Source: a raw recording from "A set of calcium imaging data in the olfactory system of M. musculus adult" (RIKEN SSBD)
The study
In vivo two-photon GCaMP imaging of the adult mouse olfactory system, from sensory neurons to mitral/tufted cells, comparing activity during nasal airflow (natural breathing, artificial sniffing or continuous flow) and during odors at several dilutions.

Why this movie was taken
It is one of many odor recordings, most of them narrow strips scanned at about 28 Hz to follow single sniff cycles. The mouse is tracheotomized, with artificial sniffing of one cycle per 0.6 s (inferred), about 6 frames. GCaMP3 reports calcium in mitral/tufted cells, inferred to be dendrites in glomeruli. Odor: "Hex" (hexanoic acid or hexanal) 1:100, for 12 s; onset near 55 s (about frame 73) and so end near 67 s are inferred, not recorded. Both panels show the same 286 x 24 µm strip, 0.66 µm per pixel. Top: fluorescence, lightly smoothed. Bottom: dF/F against the 48-53 s mean, 4 µm blur: black no change, red/yellow/white increases, blue/cyan decreases. Each of 292 frames averages 3 scans, 0.096 s apart, 48.0-75.9 s of an 81 s recording. No motion or bleaching correction, so drift or focus change can mimic signal; detector offset is not subtracted. No breathing trace.

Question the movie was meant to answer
Does mitral/tufted calcium change around the odor period, in which direction, where along the strip, and with any relation to the sniff cycle?

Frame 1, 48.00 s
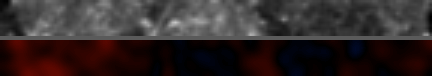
Mitral and tufted cells, the output neurons of the olfactory bulb, appear here probably as apical dendritic tufts packed into glomeruli. Each glomerulus collects axons from sensory neurons expressing one odorant receptor, and those axons release glutamate onto the tufts. Periglomerular and short-axon cells shape that input with local inhibition, so an odor can raise calcium in some glomeruli and lower it in others. GCaMP3 reports that calcium with a lag, smoothing over individual spikes. Airflow alone can also drive sensory neurons, partly through their mechanosensitivity, so artificial sniffing may pace the bulb before any odor arrives. The experiment asks how the hexanoic acid or hexanal adds to, or suppresses, that activity.

The strip is now in its pre-odor state. Two brighter stretches of textured neuropil and a dimmer one, separated by dark gaps, are probably neighbouring glomeruli; the gaps may hold vessels or unlabelled cells around them. Calcium sits slightly above the baseline mean across the first bright territory, while the second and the dim one stay near it, with small patches just below. This weak unevenness could reflect a sniff phase or spontaneous activity in one glomerulus, but one frame cannot separate these from noise or slight drift.

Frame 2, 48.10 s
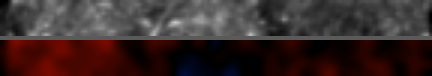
The tufts in the first territory gain a little more calcium, from about 5% to 9% above baseline, and the elevation now spreads more evenly, fading toward the boundary with the second territory, whose centre stays at its mean. Such a boundary is what a glomerular unit would produce: sister mitral and tufted cells there share the same receptor-specific axons, and in other work they are also coupled by dendritic gap junctions and glutamate spillover, so their tufts tend to rise together. If real, this is probably airflow-driven or spontaneous input, since the inferred odor onset is still seven seconds away.

The dim territory rises too, from near its mean to about 3% above it along its whole length, so the first territory is not acting alone; only the second stays flat. One 0.1 s step covers only a sixth of the inferred sniff cycle, so sniff pacing would have to show as a rise and fall recurring about every 0.6 s; slow drift remains possible.

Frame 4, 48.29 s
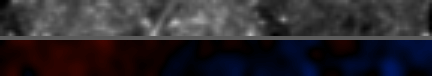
The tufts in the first territory are losing calcium: their elevation holds near 8% through 48.19 s, then halves within about a tenth of a second. The dim territory starts falling one step earlier and slips below its mean, and the second dips slightly too, so the decline spans the strip, though the first territory remains relatively highest.

A shared fall could be the trough of a sniff-paced cycle. As airflow-driven glutamate release wanes and local inhibition acts, tuft calcium channels close and pumps clear the ion. GCaMP3 typically decays over hundreds of milliseconds (about 220 ms in beating heart cells, PMC4630588), so such a quick drop fits only a small modulation riding on a raised baseline. The bright processes between the first two territories stay in place, arguing against large sideways movement, but a slight focus change could dim everything together.

The first and dim territories rose together at 48.10 s and now fall together, which favours common input over one independently active glomerulus. A matching rise within the next half second or so would favour sniff pacing.

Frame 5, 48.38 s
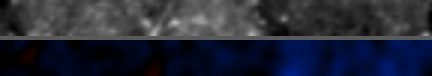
The tufts across the whole strip are still losing calcium. The first territory gives up its remaining elevation and now sits at or just below its mean, apart from two small patches. The second is slightly low throughout, and the dim territory is lowest, nearly 7% below its mean, especially along its edge with the dark gap and at its far end.

A decline shared by all three territories, now over two successive steps, fits input they have in common better than events in single glomeruli. The waning phase of a sniff would do this: sensory axons release less glutamate, and calcium is pumped out while GCaMP3 unbinds it. The deeper dip in the dim territory need not mean stronger inhibition: since 48.10 s it has fallen about 10 percentage points, much as the first has, but from a lower start. The second has lost only about 3. The bright processes keep their positions, but a slight focus shift could still lower everything together. Recovery within a few frames would favour sniff pacing.

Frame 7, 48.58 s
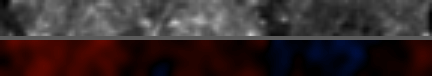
Tuft calcium has bottomed out and is rising again, as the earlier notes said sniff pacing would require. The tufts stay low at 48.48 s, then recover within a single step: the first territory climbs clearly above its mean and the second slightly above it. The dim territory recovers only partway, its middle still a little low and its far end just positive.

A new pulse of airflow probably drives sensory axons to release glutamate onto all three glomeruli, opening calcium channels in the tufts. The high returns about 0.6 s after that at 48.00 s, matching the inferred sniff period, though one cycle cannot establish a rhythm. The first territory leads at both highs, so its receptor input may be more airflow-sensitive, which partly restores the glomerulus-specific reading.

The bright processes hold position, but a brief focus shift, for instance from the mouse's own tracheal breathing, could also lift the whole strip. Repeated cycles would help decide.

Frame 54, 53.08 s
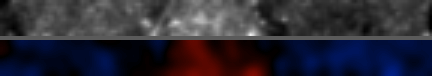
The tufts keep cycling with the sniff rhythm: since 48.58 s the first territory has peaked about every 0.6 s, which makes airflow-paced glutamate input much more convincing than one cycle could. The balance between glomeruli also wanders before any odor is expected. The dim territory pulses most strongly of the three near 49.92-51.07 s, to about 11% above its mean, then weakens until even its 52.89 s peak stays below baseline. The second is nearly flat around 51.1 s and then pulses to 6-8% from 51.74 s.

In the latest cycle the strip is lowest near 52.70 s, the first and dim territories peak at 52.89 s, and the second peaks about a tenth of a second later and is still raised at 53.08 s. The second has trailed the first by about 0.1-0.2 s in every cycle since 49.8 s, so glomeruli probably follow the sniff at different phases, through receptor-specific input timing and local inhibition.

The changing strengths could reflect spontaneous shifts in input or inhibition, or a slow focus tilt. The earlier idea that the first territory is the more airflow-sensitive now looks doubtful.

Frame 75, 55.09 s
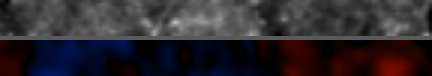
Tuft calcium goes through another sniff-like cycle, and at the end the dim glomerular territory breaks away from the other two. The first territory rises clearly at 54.62 s while the second is still slightly low. All three are up at 54.71 s, the second holds on longest, and the whole strip is low by 55.00 s. The second trails again, supporting glomerulus-specific timing of airflow input, and its elevation at 53.08 s, which was gone by 53.27 s, was this late phase rather than a lasting rise.

At 55.09 s the dim territory rises within one step to about 5% above its mean, most at its far end, while the first stays low and the second stays near or just below baseline. This falls at the inferred odor onset, so its receptor may be starting to respond. However, the rise is smaller than this territory's own airflow pulses near 50-51 s, and the far end also rose early in the preceding cycle. A slanting process in the first territory fades too, so a focus tilt is possible. Persistence over further sniffs would favour odor.

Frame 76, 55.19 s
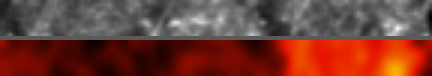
The tufts of the dim territory now fill with calcium almost together, probably the first odor-driven burst. The weak rise at 55.09 s becomes, one step later, about 40% above baseline across the whole territory, several times any earlier sniff-paced swing, and it drops off sharply at the dark gap. That border is what a glomerulus would give: axons carrying one receptor type release glutamate onto sister mitral and tufted cells, whose tufts depolarize together and open calcium channels. The far end still leads. Its neuropil is among the brightest there, so low baseline fluorescence does not explain its lead; more strongly driven tufts or a second glomerulus might.

The first and second territories rise together, about one sniff period after the 54.62 s rise. The first reaches 8%, which airflow alone has produced before. The second reaches 12%, above any of its earlier peaks and without its usual lag, so odor may already be adding to its input. Bright processes hold position and the slanting one is visible again, making a focus tilt less likely. Odor timing remains inferred.

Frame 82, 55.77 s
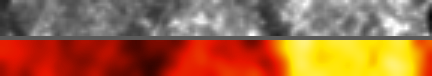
Odor-like drive now reaches all three glomerular territories, but they handle it differently. The dim territory's tufts climb steeply to about 89% above baseline at 55.48 s, fall back to 74% at 55.67 s and are rising again at 55.77 s. So they too follow the sniff, but from a base that stays high, probably because sensory glutamate release, recurrent excitation among sister tufts and slow GCaMP3 decay together outlast one sniff. The originally dim neuropil is now as bright as its neighbours.

Tufts in the first and second territories jump together by 55.29 s, peak near 41% at 55.38 s, a frame before the dim territory, and lose more than half the gain by 55.67 s. That peak far exceeds their earlier airflow swings, so odor now drives the first as well; weaker receptor activation or faster inhibition could explain their transience. At 55.77 s the second rises again while the first stays low, so the second's pre-odor lag does not carry over. This renewed rise comes about one sniff after 55.19 s, suggesting that sniffing paces odor input. Bright processes keep their places, and the lower signal between territories argues against a uniform focus change.

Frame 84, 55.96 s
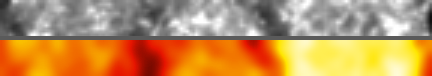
Tufts in all three territories take a second odor-driven pulse of calcium, about one sniff after the 55.38 s peak. The second territory, already rising at 55.77 s, climbs mostly by 55.86 s. The first starts lower, rises at both steps and catches up by 55.96 s, so here the first trails the second. This renewed rise suggests that their earlier fall was the end of a sniff's glutamate pulse, perhaps sharpened by inhibition, rather than lasting adaptation or suppression.

The dim territory's tufts gain about 36 percentage points from their 55.67 s dip, much the same as their neighbours, but from a far higher base, to about 110% above baseline. The new pulse therefore adds to calcium and GCaMP3 signal that did not clear after the first sniff, and successive inputs sum.

The boundary between the first and second territories rises least, as expected if responding tufts stay within glomeruli; its small gain may be out-of-focus light. Processes hold position, so a focus shift is unlikely.

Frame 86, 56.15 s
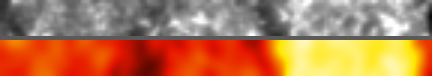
Tufts in all three territories are coming off their second odor-driven pulse, with the dim territory about a tenth of a second behind. The first and second peak at 55.96 s, slip by 56.05 s, the second more, and drop clearly by 56.15 s to about 38% above baseline. The dim territory's tufts are still gaining at 56.05 s, where they reach about 114%, and then lose about 7 points along their whole length by 56.15 s. That first step down is as large as their neighbours' first step after their own peak. The dim territory is therefore turning later rather than holding its calcium.

Waning glutamate release, probably helped by periglomerular inhibition, would let pumps clear the ion. The later turn could reflect longer sensory input to the dim glomerulus or prolonged tuft depolarization. A sensor near saturation would also round off the peak and delay the visible fall, so the lag need not mean different input. Processes keep their places, and the unequal timing argues against a uniform focus shift.

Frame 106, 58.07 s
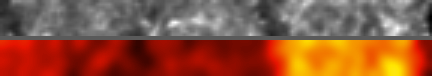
Odor drive has settled into repeated sniff-paced pulses in all three territories, and the dim territory's pulses have deepened. From a low at 57.49 s, tufts gain calcium to a high near 57.78 s, where the first and second turn, while the dim territory crests by 57.88 s. All then fall quickly to another low by 58.07 s, about one sniff later. Even the lows stay above baseline, so each glomerulus carries a sustained elevation under its pulses, largest in the dim territory.

That territory's highs step down with each sniff, from 106% near 56.53 s to 99% and 91%. Its lows sink faster, from 92% at 56.34 s to 59%, so its swing has grown to 30 points or more. Summation has therefore given way to decline. Sensory axons probably release less glutamate as their receptors adapt, or local inhibition has strengthened, letting calcium drop further between sniffs. The visible swing also makes full sensor saturation unlikely now.

The first and second territories' highs have slipped too, from just over 50% at 55.96 s to about 42%, so they may be starting to weaken. Processes hold position, though small sniff-locked focus shifts could contribute to the common swing.

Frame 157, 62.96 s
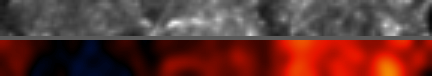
The odor response has weakened well before the inferred odor end near 67 s, although sniff pacing persists. The dim territory's tufts lose calcium in two stages: their highs fall from 74% near 58.35 s to 53-60% by 59-60 s, hold at 56-60% through 61.4 s, then drop to 47% by 62.67 s, below the 58.07 s low. Their remaining calcium is greatest in the edge near the dark gap and in the bright far-end neuropil, while the middle has lost more, so tufts there may receive different drive or the territory may contain more than one glomerulus. Receptor adaptation in sensory axons, stronger presynaptic or periglomerular inhibition, or both probably cause the decline. In other mice a 30 s odor weakened later glomerular odor responses but not responses to direct nerve stimulation, pointing to the sensory neurons (PMC4585128).

The first territory has lost its sustained elevation: its tufts peak at only 11% near 62.57 s and are back at baseline by 62.86 s. The second peaks in the same frame but higher, at about 21%, holds through 62.67 s and stays positive between pulses. Bleaching or focus drift may contribute, but the steady layout and unequal losses argue against a uniform artefact.

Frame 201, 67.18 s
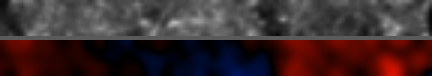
Mitral and tufted tufts still pulse with the sniff, but the odor-driven drive has weakened further and may now be failing. The dim territory's highs hold near 40% from about 63.7 to 65.6 s, then slip. In the latest pulse its tufts rise over about 0.3 s to only 30% at 66.79 s, roughly the level they held between pulses at 62.96 s, then fall to about 11% by 67.08-67.18 s. The edge by the dark gap and the far-end neuropil remain highest. Continuing receptor adaptation or local inhibition probably explains the slow loss.

The first territory keeps pulsing from near baseline, to about 13% at 66.79 s, so its weak peak at 62.57 s was not the start of silence. The second peaks at the same time, then drops slightly below baseline, perhaps through inhibition.

At 67.18 s, about one sniff after 66.60 s, the first territory is just turning up again, but the dim and second are not. Odor may be ending, leaving airflow to drive the first; a slightly late sniff would delay all three. The second's bright processes dim while the first's texture strengthens, so a focus tilt may contribute.

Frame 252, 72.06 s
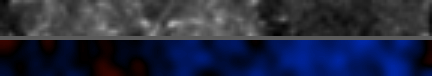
The odor-driven drive has collapsed, and tufts in the dim territory now hold less calcium than before the odor. Their calcium slid without a new pulse from 11% above baseline at 67.18 s, through baseline near 67.5 s, to about 12% below it by 68.2 s, and has stayed there. The first territory meanwhile pulsed to about 10% at 67.37 s, so the sniff came and only the odor drive was missing, which fits the inferred odor end and rules against the late sniff I considered.

The undershoot tends to be deepest in the edge by the dark gap and the far-end neuropil, the parts most active before. That match suggests an after-effect of activity: adapted sensory axons may release less glutamate to plain airflow, while lingering inhibition or calcium-activated potassium currents keep the tufts quiet. Sniff pulses have almost vanished there.

The first territory's tufts still swing, from slightly positive at 71.49 s to a low near 71.87 s, nearly recovering by 72.06 s, so airflow probably still paces them. The second stays about 10% low with small fluctuations, although it responded less than the dim territory, so the undershoot does not simply scale with response size. Bleaching or slow focus drift could contribute, but the processes between the first two territories lose only a few percent, so a uniform loss is not enough.

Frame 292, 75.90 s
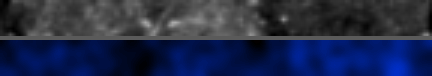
The dim territory's tufts remain about 12% below their pre-odor calcium, about nine seconds after the inferred odor end, while airflow still paces the first territory. The first territory's tufts fall to a low near 75.42-75.52 s, climb almost to baseline by 75.71 s, with slight positive patches near the second territory, and slip again by 75.90 s. These swings keep about three quarters of their pre-odor size. The second fluctuates between near and below baseline, more weakly than before. The dim territory's pulses are reduced to about 1%, from about 4% before odor, and its far end stays lowest.

Such a lasting deficit makes calcium-activated potassium currents, which I suggested earlier, less likely to explain it alone. Slow recovery of adapted sensory axons or prolonged presynaptic inhibition fits better, because either would remove tonic airflow drive and the airflow pulses together. Bleaching or focus drift may contribute to the strip-wide lowering. Uniform bleaching would not make the dim territory lose most or flatten its pulses, but uneven focus drift could. Steady processes rule out only large sideways motion, so the undershoot is less certain than the odor-period rise.

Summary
Sensory axons carrying one receptor type converge on each glomerulus and excite mitral/tufted cell tufts with glutamate, while local interneurons restrain them. GCaMP3 reports the resulting tuft calcium. Three territories, probably glomeruli, appear here. Before odor (48-55 s), their tufts rose and fell about every 0.6 s, probably driven by artificial sniffs, with peaks of up to about 10% and the second territory trailing by about 0.1 s. At 55.09-55.19 s the dim territory's tufts filled with calcium almost together, and its two neighbours joined by about 55.2-55.3 s with smaller, more transient pulses. The dim territory peaked near 114% above baseline at 56.05 s, then declined, fastest to about 59 s, while its pulses continued. Sensory adaptation, growing inhibition, or both could explain this. Between pulses, the first territory was back near baseline by about 63 s and the second by about 64 s. The dim territory's calcium collapsed at about 67-68 s and remained about 12% below baseline to 75.90 s. Adapted input or lasting inhibition could cause that undershoot, but focus drift or bleaching may contribute.

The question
Yes, for the odor response: tuft calcium rises at the inferred onset, from 55.09-55.19 s, and falls at about 67-68 s. The rise is by far largest and longest in the dim territory; the other two peak at just over 50% (55.96 s). Three companion trials of the same odor show the same order, direction and decline. No territory shows clear suppression as its main odor response, though the second dips slightly below baseline as the odor ends. After odor the whole strip lies below baseline, most deeply in the dim territory. Pulses recur about every 0.6 s throughout (during odor, high at 57.78 s, low at 58.07 s) and fit sniffing; the second's lag disappears during odor. The answer is therefore clear for direction and place, good for rhythm, and partial for true sniff phase and for the undershoot, because there is no breathing trace, recorded valve time or motion correction. Sideways drift stays within about 0.2 µm, but depth is unchecked.

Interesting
The dim territory's tufts are pulsed from the first odor sniff, but their early troughs are shallow: they fall by 14 and then 22 points after the first two pulses, against 23-30 in the neighbours, and by 30 or more later. Shallow first troughs recur in the companion trials. Calcium and sensor signal still building up, with partial saturation, could flatten them; falling receptor drive or strengthening inhibition could then let tufts reset more fully. I am fairly sure of the change, not the cause. Imaging sensory axons and tufts together, with GABA-B receptors blocked, would help separate these.

The territory with the strongest odor response shows only small pre-odor pulses, on average no larger than the first territory's. Airflow and odor sensitivity may therefore be set separately, by receptor type or local inhibition. Confidence is moderate, from one set of glomeruli. Testing several airflow rates and odor dilutions in them would tell.

After odor, the dim territory reaches its undershoot by about 68.2 s and loses most of its airflow pulses, from about 4% to 1%, while the first keeps about three quarters of its own. Loss of baseline and pulses together suggests lost airflow drive. In other mice, a 30 s odor left sensory neurons adapted for minutes (PMC4585128), so peripheral adaptation is plausible. Both features recur in the companion trials, and fluorescence does not fall steadily from trial to trial, which argues against bleaching; an odor-locked focus change remains possible. Confidence is moderate. No-odor trials, a calcium-independent reference dye and longer recordings would test it.

